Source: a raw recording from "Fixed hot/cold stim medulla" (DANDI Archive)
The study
Live larval zebrafish are imaged while the water flowing past them is warmed and cooled, to ask how medulla neurons represent hot and cold. Hindbrain planes are recorded one after another, each during its own run of the same temperature sequence.

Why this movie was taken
It is one plane (index 16) of fish 62, 5 days old, nac -/-; Elavl3-H2B:GCaMP6s, and was not chosen for what it shows. It is aimed at the medulla but may include neighbouring regions. The indicator is in neuronal nuclei: each small spot is a nucleus, brighter when its neuron is active. One grey panel; 171 frames, each a 6.3 s average of 15 raw frames, 0-1068 s; 0.893 µm per pixel. Approximate temperatures: 24.6 °C at first; cooling to 20.4 (37-85 s); stepwise warming to 31.1 (85-230 s); held near 30.8 to 317 s; cooling to 20.5 by 424 s and 19.0 by 503 s; warming to 25.2 by 635 s and 29.9 by 674 s; held near 30.3 to 736 s; stepwise cooling to 20.1 by 936 s; near 19.5 to 977 s; warming to 25.7 by 1014 s, then small changes. Averaging and 1.3 px smoothing hide fast events; speckle is photon noise. Contrast is fixed; motion, focal drift and bleaching are uncorrected.

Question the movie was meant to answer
Does nuclear fluorescence in this plane change with water temperature, and if so where and when?

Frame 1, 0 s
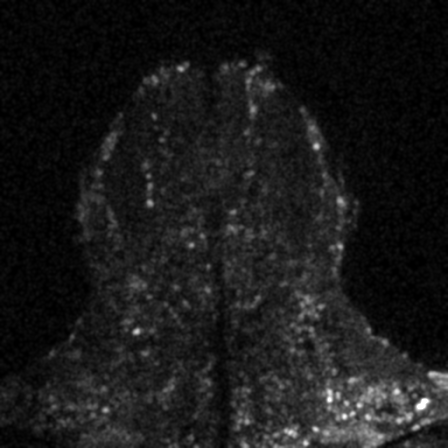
The medulla, the caudal hindbrain, turns sensory input into motor commands, and the experiment asks how its neurons represent hot and cold. In larval zebrafish, other work shows that trigeminal neurons sense water temperature on the head and project into the hindbrain, where some cells follow the temperature level, others its rate of change, with separate heating- and cooling-activated types. Here, H2B holds GCaMP6s in neuronal nuclei, so calcium entering during firing brightens the nucleus, with a lag of seconds. Cooling, then warming well above the start, should separate these types; responses returning in the second cycle would argue against chance or drift.

At about 24.6 °C, before any change, the plane cuts both halves of the brain across a dark, cell-poor midline. Most nuclei are dim, with brighter ones scattered along the outer margin, in short files beside nucleus-poor territory that is probably neuropil, and most densely in the broad region beyond the narrow waist, on one side. That asymmetry could be a tilted plane or uneven expression as easily as activity. The brightest elongated patches at the edge may not be neurons. A single frame cannot separate firing from indicator level, so this is only the baseline.

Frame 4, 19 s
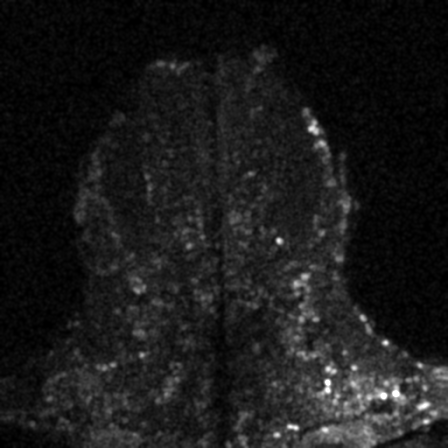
The brain is still at its starting temperature, so nothing here can be a thermal response; most of the change is probably different cells entering the optical section as the plane settles in depth. Whole groups change together with the anatomy: the file of nuclei beside the probable neuropil fades on one side, another file near the tip of the dome is lost, the midline gap extends further into the dome, and the outer margin is redrawn by other nuclei. Firing would change nuclei within a fixed outline. Most of this happens by 13 s, and the pattern then changes much less, so 13-19 s is a better baseline than the first frame.

One isolated nucleus just before the waist is bright at 13 s and stays so at 19 s. It may be a neuron that fired spontaneously, since GCaMP6s in the nucleus decays over seconds, or one that drifted into focus. The densely bright region beyond the waist remains one-sided, which still fits tilt or uneven expression.

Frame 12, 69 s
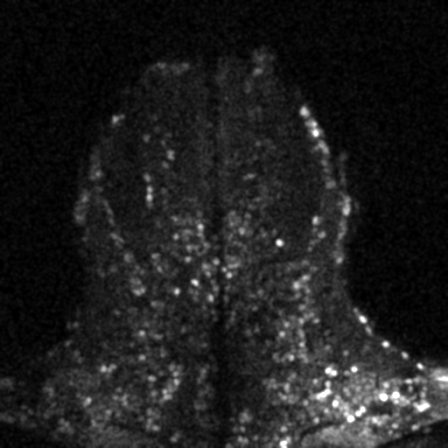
Cooling is probably recruiting neurons on both sides of the hindbrain. Water began to cool at about 37 s, yet H2B-GCaMP6s changes little through 44 s. A few nuclei brighten by 50 s, and by 63-69 s many do: a cluster flanking the midline near the waist, the files beside the probable neuropil, and scattered cells in both halves of the broad region. Many light up individually while the isolated nucleus and the lateral column beyond the waist stay nearly steady, which favours calcium entry over a general gain in signal. The delay could reflect a temperature threshold, accumulating input or slow nuclear calcium. Cooling is still under way, so cold level, cooling rate and arousal or motor activity cannot be separated.

Some outlines at the lateral margin also change, so drift in depth may contribute; reversal on warming would be the test.

The isolated nucleus has stayed bright since 13 s, so a single spontaneous burst is now unlikely; sustained firing or high indicator level fits better.

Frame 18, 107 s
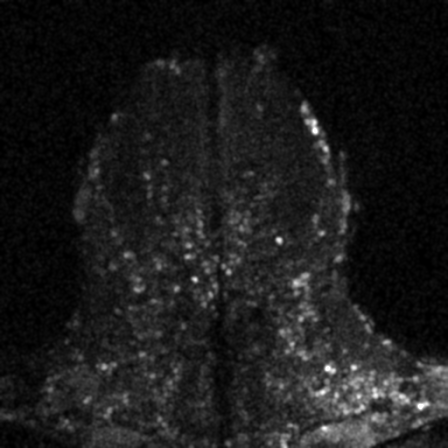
Many of the neurons that brightened during cooling are now dimming, as expected if falling temperature drove them, but drift in depth weakens that reading. H2B-GCaMP6s stays high or rises slightly through 82 s, is lower by 88 s, just after warming begins at about 85 s, and keeps declining to 107 s. The loss is strongest in the file beside the probable neuropil and on both sides of the broad region, while the isolated nucleus and several nuclei near the midline at the waist stay bright. Because the water is probably still colder than at the start, so early a decline would fit cells sensitive to cooling rate better than to cold level; fading arousal would also fit.

However, the beaded row along the margin beyond the waist fades and changes outline by 101-107 s, and the file was also lost during the initial settling. My reversal test is therefore not clean: the plane may be shifting, perhaps with temperature itself.

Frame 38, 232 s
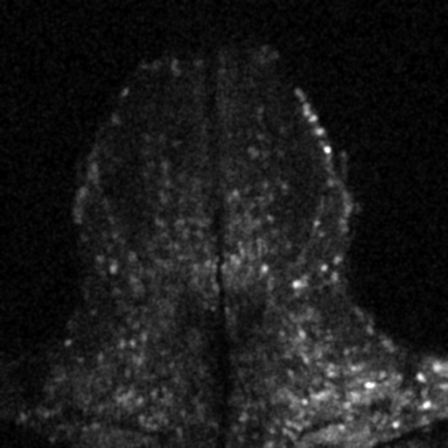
Warming does not recruit the hindbrain as broadly as cooling seemed to; it ends the remaining midline signal in a second step. Nuclei flanking the midline at the waist stay partly bright while the water is held near 23.9 °C, flare briefly at 144 s, then dim by 157 s as warming resumes and stay dim to 214 s. That fits less drive to cooling-activated neurons, though drift could also remove them. One candidate for heating activation is a nucleus beside the probable neuropil at the waist. Its H2B-GCaMP6s steps up at 107-119 s, near 23.7 °C, and stays high, while its dimmer neighbour keeps its place and shape, favouring calcium over refocusing. It does not rise further between 24 and 31 °C, so it is not graded with heat. Two nuclei nearer the margin appear by about 170-188 s, but could have drifted in.

The isolated nucleus, steady to 138 s, dims from 144 s as the water warms past 24 °C, is at about half by 170 s and is gone by 220 s, so it was not the steady reference I took it for; warming may have silenced it, or it left the plane gradually.

At 232 s, near peak temperature, streaked nuclei at the midline and altered patterns on both sides indicate tissue movement. The larva may be struggling against heat, as larvae do in other work, so the brighter midline band is not evidence of firing.

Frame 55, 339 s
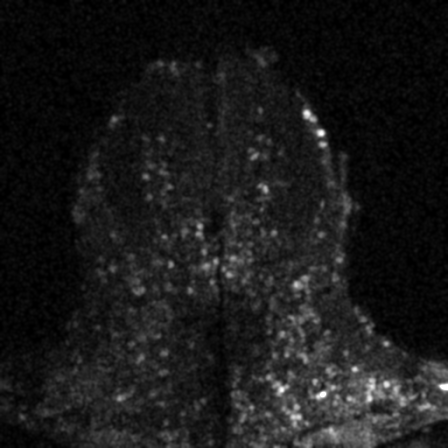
In sustained heat the hindbrain does not settle: neurons beside the midline brighten, but the tissue keeps moving in and out of the section. By 251 s the streaking is gone, and paired files of nuclei have emerged on both sides of the dome. Nuclei flanking the midline at the waist brighten between 245 and 264 s, about 20-30 s after the water levels off near 31 °C, so accumulating heat input or arousal could be recruiting them. From about 289 s, however, their H2B-GCaMP6s flips between high (295, 314 s) and low (302, 320 s), and the broad region swaps its nuclei in the same steps. The layouts at 302 and 320 s resemble each other more than the one at 314 s between them. Firing would not exchange whole layouts and bring them back within seconds, so jumps in depth, probably from repeated movement, explain much of this.

The files' return near 30.8 °C weakens my earlier reading that cooling recruited them. The heating candidate at the waist remains visible but dips around 270 s and again at 339 s, so it does not simply report temperature level.

Cooling began at about 317 s, yet no broad response is evident by 339 s. The water is probably still near 29 °C, so a cold-level response need not have started; an early response to cooling rate is not evident.

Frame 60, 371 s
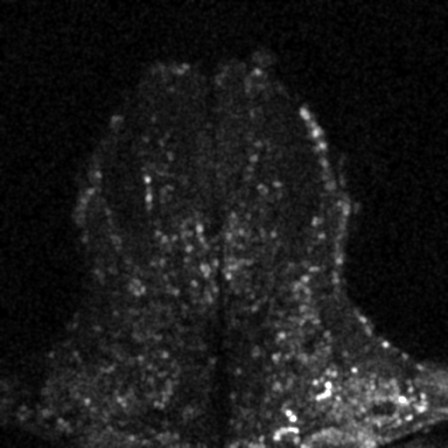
The hindbrain probably moves through the optical section again as the water cools, so no clean cooling response stands out. Most of the change comes between 346 and 358 s, and the new pattern then largely holds to 371 s, although cooling continues steadily. By then the water is probably near 26 °C, still above the starting temperature, so a response to absolute cold need not be expected.

On one side of the dome, scattered nuclei give way to a tight bright row beside the probable neuropil, while the opposite file dims. These neurons could be firing, but new cells also line the lateral margins and many nuclei in the denser half of the broad region are lost, as expected from refocusing. Short curved rows of very bright nuclei, touching so closely that they look continuous, appear near the far edge of the broad region, which is probably rostral because the hindbrain narrows toward the spinal cord at the dome's end. They could be active neurons or a strongly labelled row entering the section.

Several nuclei beside the midline at the waist stay visible, so the shift is probably small or tilted. The heating candidate at the waist fades steadily through this cooling, as withdrawn heat drive or the same shift would produce. A file also brightened during the first cooling, so depth may vary with temperature and mimic tuning.

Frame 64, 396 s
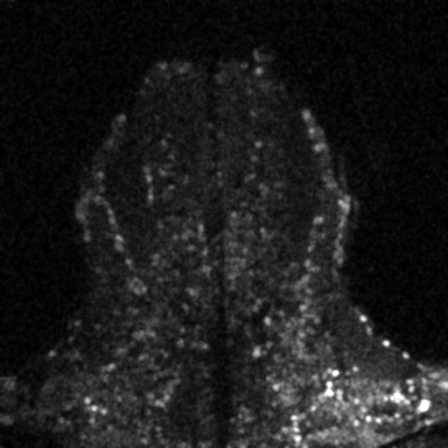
Continued cooling still recruits no clear, sustained population. Some neurons lose signal instead: H2B-GCaMP6s in nuclei flanking the midline at the waist is strong at 371-377 s, even swelling briefly on one side, then drops on both sides by 383 s and stays low. The bright row beside the probable neuropil fades in the same step, so the response I considered there is not sustained by falling temperature. Less heat drive or the end of a brief burst could explain both losses, but the swelling at 377 s looks blurred and the whole field dims in the next step, so movement is the likelier cause. The curved rows near the rostral edge also thin out, leaving fewer of their nuclei bright.

Between 390 and 396 s the change reverses over much of the broad region, which brightens within one 6 s step as thin files come to line the lateral edges of the probable neuropil on both sides. That is too abrupt and widespread for steady cooling to explain, and fits the section now cutting the bordering cell layer. Two beads on the margin beyond the waist hold steady, so the movement is probably uneven. Near the midline, one nucleus appears at 377 s and another at 383 s, both present at 396 s; they are possible cooling-activated neurons, but could have drifted in.

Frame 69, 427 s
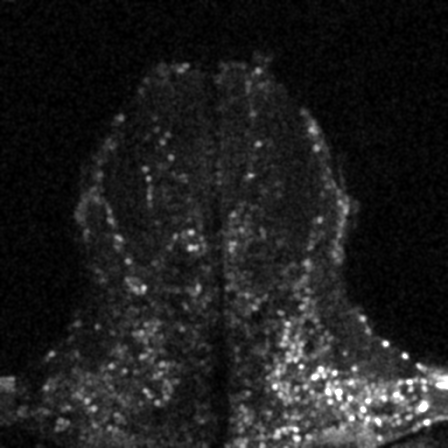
Cold is probably recruiting neurons again, at much the same temperature as in the first cooling. As the water falls through roughly 22 °C toward 20.5 °C, H2B-GCaMP6s rises in many nuclei of the denser half of the broad region, more weakly in the other half, and in a cluster beside the midline, mostly on one side. A cold threshold would explain why earlier cooling from the hot period recruited so few.

The rise is gradual from 408 to 427 s, and the layout carries over from each frame to the next while nuclei brighten and further ones emerge among them. The marginal beads and neuropil-bordering files stay in place. This favours calcium entry over a jump in depth, although slow drift or sharper focus could contribute. The isolated nucleus that was bright at this temperature in the first cooling is still only faint, so not every cell that was bright then has returned, and the section may not be at the same depth. The two near-midline nuclei I considered cooling-activated are lost by 415 s, so sustained cold activation is unlikely there. The nearly steady cold ahead should help separate cold level from cooling rate.

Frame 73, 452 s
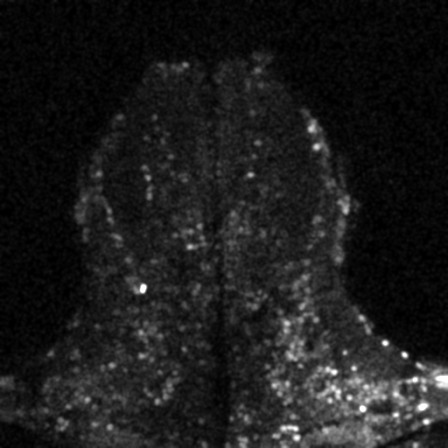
The cold response I suggested is not sustained: neurons of the denser half lose signal while the water stays cold and cools only slowly, from about 20.5 toward 20 °C. H2B-GCaMP6s peaks at 427 s, just as fast cooling ends, and falls stepwise from 433 s in many nuclei there, and more weakly beside the midline at the waist. The marginal beads stay bright and the layout remains largely recognisable, so some real loss of calcium is plausible. Cooling has slowed about fivefold, so waning rate-driven input or adaptation would fit better than simple coding of cold level. A temperature effect on the indicator's own brightness would also have persisted in the cold. Because equally fast cooling from the hot period recruited few cells, rate would probably have to act together with a cold range.

One nucleus at the lateral waist, on the sparser side, does the opposite. It had begun to brighten with the others by 415 s, but keeps rising to a peak at 440-446 s and stays high at 452 s as its neighbours fade. It is a candidate for cold-level activation, but fine patterns and the rostral tissue edge also shift, so slow refocusing could contribute to both changes.

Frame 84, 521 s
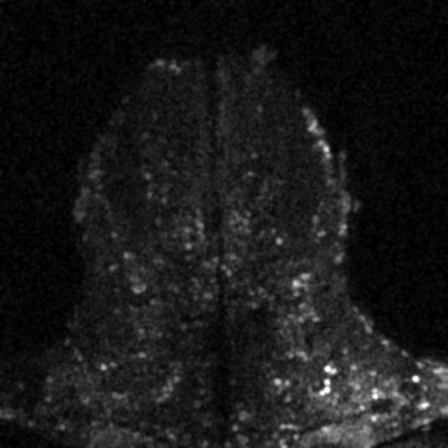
Most of the cold-period signal keeps waning, but a few neurons do the opposite. A tight group in the denser half brightens by 465-477 s, as the water creeps toward 19 °C, and stays bright to 521 s while many neighbours dim. One nucleus between midline and margin at the waist also emerges by 465 s, roughly doubles by 503 s and is lower by 521 s. It lies exactly where the isolated nucleus shone from 13 to about 150 s, so it is probably the same cell. It was bright then at 20-25 °C, yet stayed faint as the second cooling crossed that range, so temperature level alone does not set its signal; sustained firing in deep cold or slow drift back into the section could.

The lateral-waist nucleus I proposed as a cold-level candidate is still near its peak at 465 s, then falls to less than half by 484 s, although the water keeps cooling slightly. It stayed bright for roughly 30 s, so it does not report cold level.

Between 509 and 521 s, soon after warming begins, nuclei dim more widely and the neuropil-bordering file largely disappears. The first cycle showed a similar loss at this point, which fits withdrawn cooling drive, but the marginal beads dim too, so a repeatable, temperature-linked depth shift remains equally plausible.

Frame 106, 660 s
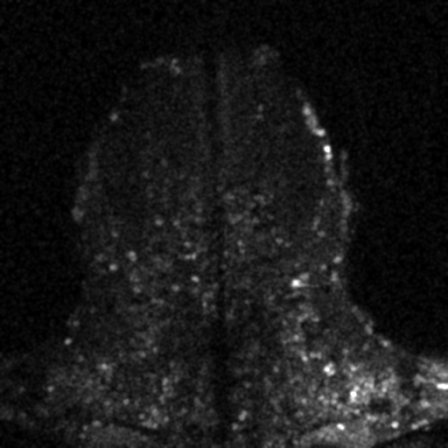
Steady warming from about 19 to 28 °C recruits no broad population, and the hindbrain seems to move back and forth through the section. In the denser half, the lower nuclei of the group I considered active in deep cold are nearly lost by 565 s, partly return at 591-635 s and are lost again at 660 s, when elongated bright tissue at the lateral edge reappears as it did at 565 s. A one-way temperature code cannot produce that sequence; reversible shifts in depth can. The upper nuclei remain, so their signal is not specific to cold.

The lone nucleus between midline and margin at the waist drops sharply at 528 s, soon after warming begins, but recovers by 540-553 s and is brighter than before at about 24-25 °C through 622 s. It then falls from 628 s and is weak at 660 s, as the water passes about 25 °C. It also dimmed as the water warmed above about 24 °C in the first cycle, so loss of drive in warmth is possible, but its strongest signal coming in mild water rather than deep cold argues against coding of cold level. The heating candidate at the waist reaches its plateau by 540 s, near 22 °C, so its signal does not need heat. On the sparser side, a few nuclei near the midline brighten by 591 s; some remain at 660 s, probably either warming-activated or drifted in.

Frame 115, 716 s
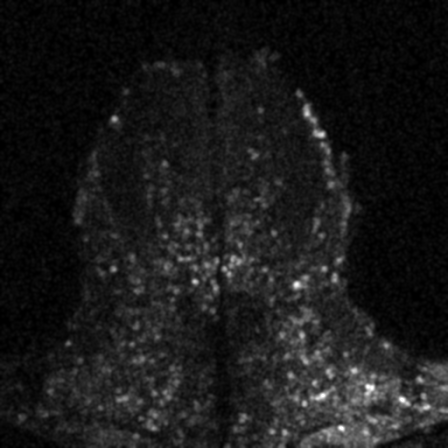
Sustained heat probably recruits neurons flanking the midline at the waist. Their H2B-GCaMP6s changes little until about 691 s, then rises on both sides by 697-704 s, after the water has settled near 30 °C, and is stronger by 716 s. Nuclei beside the midline also brightened during the first hot plateau, with a similar lag of tens of seconds, so chance is less likely. A threshold, accumulating heat input or arousal could explain that delay; no tissue streaking accompanies it this time.

Up to 704 s the rostral edge tissue and a bright nucleus at the lateral waist hold their places, which favours calcium for the early rise. By 716 s, however, the mosaic of the broad region is replaced, the edge tissue changes and a file sharpens beside the probable neuropil, so depth shift contributes to the later pattern. In the denser half, a bright cluster dims from 666 to 691 s before this reorganisation, possibly losing activity.

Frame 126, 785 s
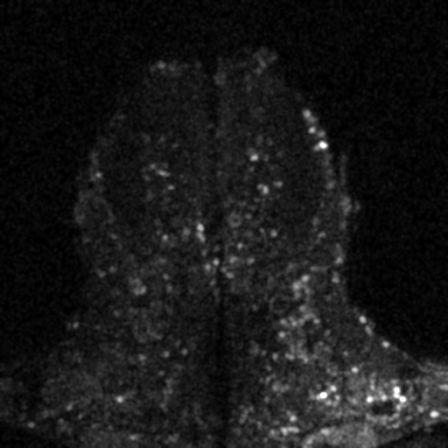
Neurons flanking the midline at the waist outlast the heat, then lose signal on both sides, so they do not simply follow temperature. Their H2B-GCaMP6s stays high after cooling begins at about 736 s and is strong, on one side even brighter, at 754-760 s. It then drops by 773 s and is weaker still at 785 s. Slow nuclear calcium or lingering arousal could carry activity into early cooling. In the previous cooling a similar loss came near 25 °C; here the water is probably still near 28 °C, so a fixed temperature threshold fits poorly.

The drop also coincides with a likely depth shift: a marginal bead on the sparser side disappears, the opposite row is redrawn, and nuclei of the broad region thin out while separate nuclei emerge beside the probable neuropil. The heat recruitment I called probable is therefore only possible. One pair beside the midline brightens by 785 s as its neighbours fade, either from cooling-related firing or better focus.

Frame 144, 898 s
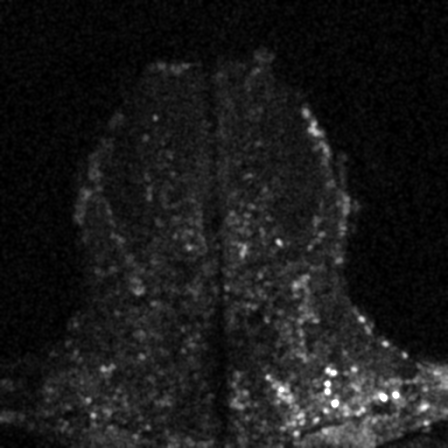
Cooling may again be recruiting a small set of neurons, after the plane first shifts. Between 785 and 823 s the scattered nuclei beside the probable neuropil and the midline pair I flagged are lost, and the mosaic of the denser half is redrawn. A sustained cooling response in that pair is therefore unlikely.

From about 861 s the layout holds better. The lone nucleus between midline and margin at the waist brightens by 854 s, near 25 °C, and keeps rising to 898 s. It is the cell seen in the previous cold period, now returning close to the temperature where it faded on warming, whereas in the second cooling it stayed faint to below 20.5 °C. A short column of rostral nuclei becomes distinct by 861 s and is brighter by 898 s. A diagonal file nearer the midline strengthens from about 892 s, after faster cooling resumes, while the marginal beads hold steady and the patch toward the waist has dimmed. Selective recurrence with cooling favours calcium entry, but a repeated, temperature-linked depth shift could return the same nuclei to the section. The coming cold and rewarming will test the lone nucleus.

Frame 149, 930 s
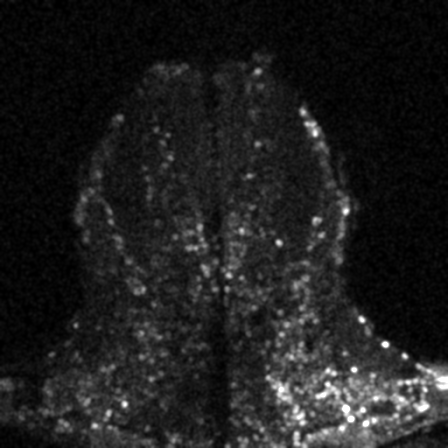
Cold probably recruits neurons of the denser half again, in the same range as in the previous cooling. H2B-GCaMP6s there rises almost continuously from about 892 s to 930 s, as the water falls from 23.5 to roughly 20.5 °C: first in the diagonal file nearer the midline, which stays bright through 917 s, then in many other rostral nuclei, with gains also flanking the midline and in the sparser half. The marginal beads and the neuropil-bordering files hold their places.

A depth shift may contribute in the middle of this rise. The short rostral column I offered as cooling-activated holds at 905 s, dims by 911 s and has largely given way to other nuclei by 917 s, along with a bright lateral pair. Because cooling continues, that column shows no sustained cold response. A thin file also emerges in the dome on the sparser side at 917 s, as refocusing would produce. Because the wider brightening starts earlier and continues afterwards with the layout largely kept, the shift does not account for all of it.

The same rise near 20-22 °C occurred at 408-427 s. Its recurrence makes chance unlikely and fits a cold threshold, but temperature-linked movement would recur too. The lone nucleus stays bright without clearly strengthening, so its signal is not graded with cold over this range.

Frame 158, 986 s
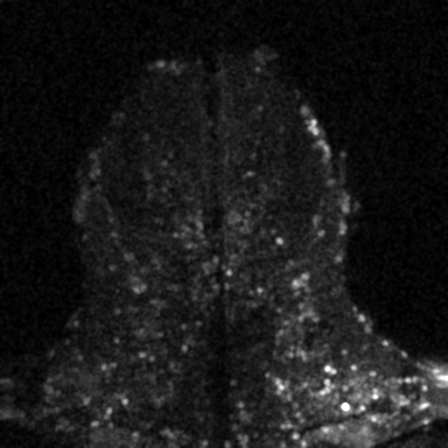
The broad cold response again fails to last. H2B-GCaMP6s in the denser half peaks around 936-942 s, as fast cooling ends, and drops by 949 s while most nuclei keep their places; it then declines slowly although the water stays near 19.5-20 °C. The previous cold period showed the same rise and fall, so adaptation, or a loss of rate-driven input once cooling slows, fits better than coding of cold level. Because the first loss comes with the layout largely intact, a depth shift is not needed to explain it, though smaller changes in the mosaic continue. Nuclei flanking the midline at the waist dip at 949 s, recover by 955 s and stay bright to 980 s, outlasting the broad response; they may be firing in deep cold or may have been refocused.

By 986 s, about 9 s after warming begins, these midline nuclei and many others dim together, as at both earlier warming onsets. Withdrawn cold drive could do this, but the marginal beads dim too, so movement is again likely. One rostral nucleus stays very bright, which argues against a uniform loss of signal. The lone waist nucleus falls by about a quarter at 986 s; the water is still well below the roughly 25 °C at which it faded before, so its test remains open.

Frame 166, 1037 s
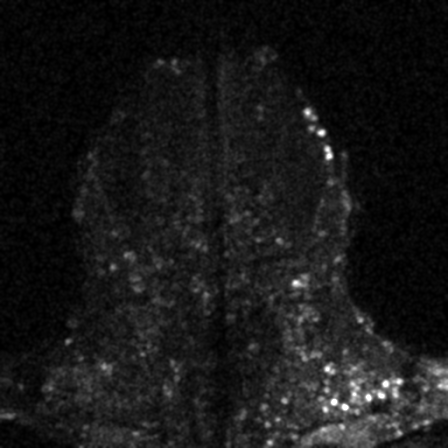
Rewarming to about 25.7 °C does not bring back a broad response, but the lone nucleus between midline and margin at the waist passes a partial test. Its H2B-GCaMP6s falls unevenly from 986 s and is weak by 1037 s, in much the same temperature range as its previous fade, while the bright pair at the lateral waist keeps its place and shape. Withdrawn cold drive is therefore plausible, although its early-warming brightening last time still argues against a simple level code.

Nuclei flanking the midline stay dim, and the sparser half loses many distinct spots. In the denser half, a short column stands out by 1011 s, weakens by 1030 s and gives way at 1037 s to a row of bright nuclei. The water is then nearly steady, so this last step is not a direct readout of temperature; a burst of firing is possible. However, bright edge tissue is lost in the same step, and the dome's marginal row had already resolved into sharp beads by 1011 s, so depth shifts remain likely for both changes.

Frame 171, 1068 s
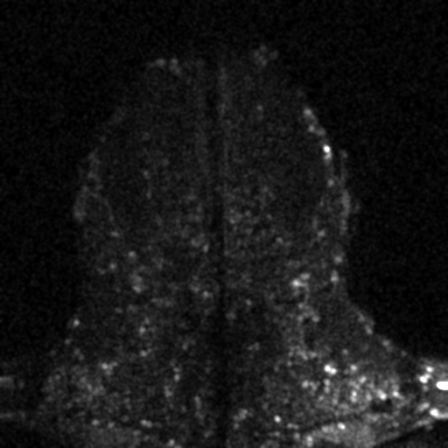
Near-steady water, close to the starting temperature, still does not keep the hindbrain's pattern steady, so depth shifts do not need a large temperature change. At 1049 s comes the most abrupt reorganisation of the whole recording: the row in the denser half largely gives way to other nuclei, a cluster near the waist appears and the neuropil-bordering files sharpen. By 1055 s the waist pattern largely returns, as expected from a brief excursion in depth. The row does not return, so a burst of firing that decayed remains possible, but very bright lateral edge tissue appears and stays, so that region probably came back at a different depth. The lateral-waist pair keeps its place, again suggesting uneven movement.

The lone waist nucleus falls further in the same step and stays weak, which fits withdrawn cold drive but equally a change of depth. Across the recording, the strongest candidate response is transient brightening as cooling approaches about 20 °C, seen in all three coolings. Each time it peaks as fast cooling ends. In the later two it wanes while the water is still cold and the layout largely holds, which refocusing alone explains poorly. Depth shifts still blur which individual neurons take part, so motion correction is needed before single cells can be assigned.

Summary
Other work shows that trigeminal neurons sense water temperature on the head and pass it to hindbrain cells that follow its level or its rate of change. Here, H2B-GCaMP6s brightens a nucleus when calcium enters a firing neuron. After early settling (0-19 s), many neurons brightened on both sides during the first cooling (50-82 s), then dimmed from about 88 s as warming began. Later coolings had the same phases near 20 °C, at 408-427 s and 892-942 s, strongest in the denser half of the broad region, which is probably rostral because the hindbrain narrows toward the spinal cord at the dome's end. Each rise peaked as fast cooling ended. The later two waned within tens of seconds while the water stayed cold, as rate-driven input or adaptation would predict. Heat recruited no broad population; midline nuclei at the waist brightened about 20-30 s into both hot plateaus (245-264 and 697-760 s), but unsteadily. Whole layouts were also exchanged. The two hot plateaus share one layout and the late parts of the cold periods resemble another, while the same temperature on cooling and on warming can show different cells, so depth probably followed temperature with a lag, with abrupt jumps (289-333, 773 and 1049 s) on top.

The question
Probably yes for cold, at the level of populations. The best evidence is transient brightening near 20 °C in three coolings, peaking at 82, 427 and 942 s, mainly in the denser rostral half, with the midline at the waist joining in most clearly in the first and third. The layout largely held while the signal rose and while it fell again. Fading in steady cold argues against both simple cold-level coding and a direct effect of temperature on the indicator, and plain neuropil brightened far less than the nuclei. Recordings of three other planes of this fish, and of one plane in another fish, brighten at the same three times, which chance or one plane's focal drift would not produce. Remaining doubts are that marginal beads also brighten in cold and dim on rewarming (by 107, 521 and 993 s), so a repeatable depth shift contributes, and that movement or arousal was not recorded. No neuron tracks temperature level cleanly, and evidence for heat responses is weaker.

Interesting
1. The lateral-waist nucleus on the sparser side rose from about 415 s, was very bright at 440-465 s and fell to less than half by 484 s. In the first and third cold periods it brightened only slightly. It may be a cold response with a large spontaneous or motor-related burst on top. Moderately sure it is calcium, since the peak far exceeds its neighbours. Faster volumetric imaging with tail recording would test this.

2. One nucleus between midline and margin at the waist was bright at 13-150 s, 465-640 s (with a dip near 528 s) and 854-1030 s, fading each time the water warmed past about 24-26 °C. It could prefer cool water. Low confidence: it stayed faint at 364-459 s while the water cooled from 26 to below 20 °C, and a nearby nucleus faded over the same interval, so depth with a lag behind temperature may explain it. Repeated cycles with depth tracking, and constant-temperature controls, would test it.

3. Rostral nuclei stay denser and brighter on one side from 0 to 1068 s. Tilt or uneven expression is most likely; lateralised activity is a guess. A full stack with a calcium-insensitive nuclear marker, in several fish, would separate these.

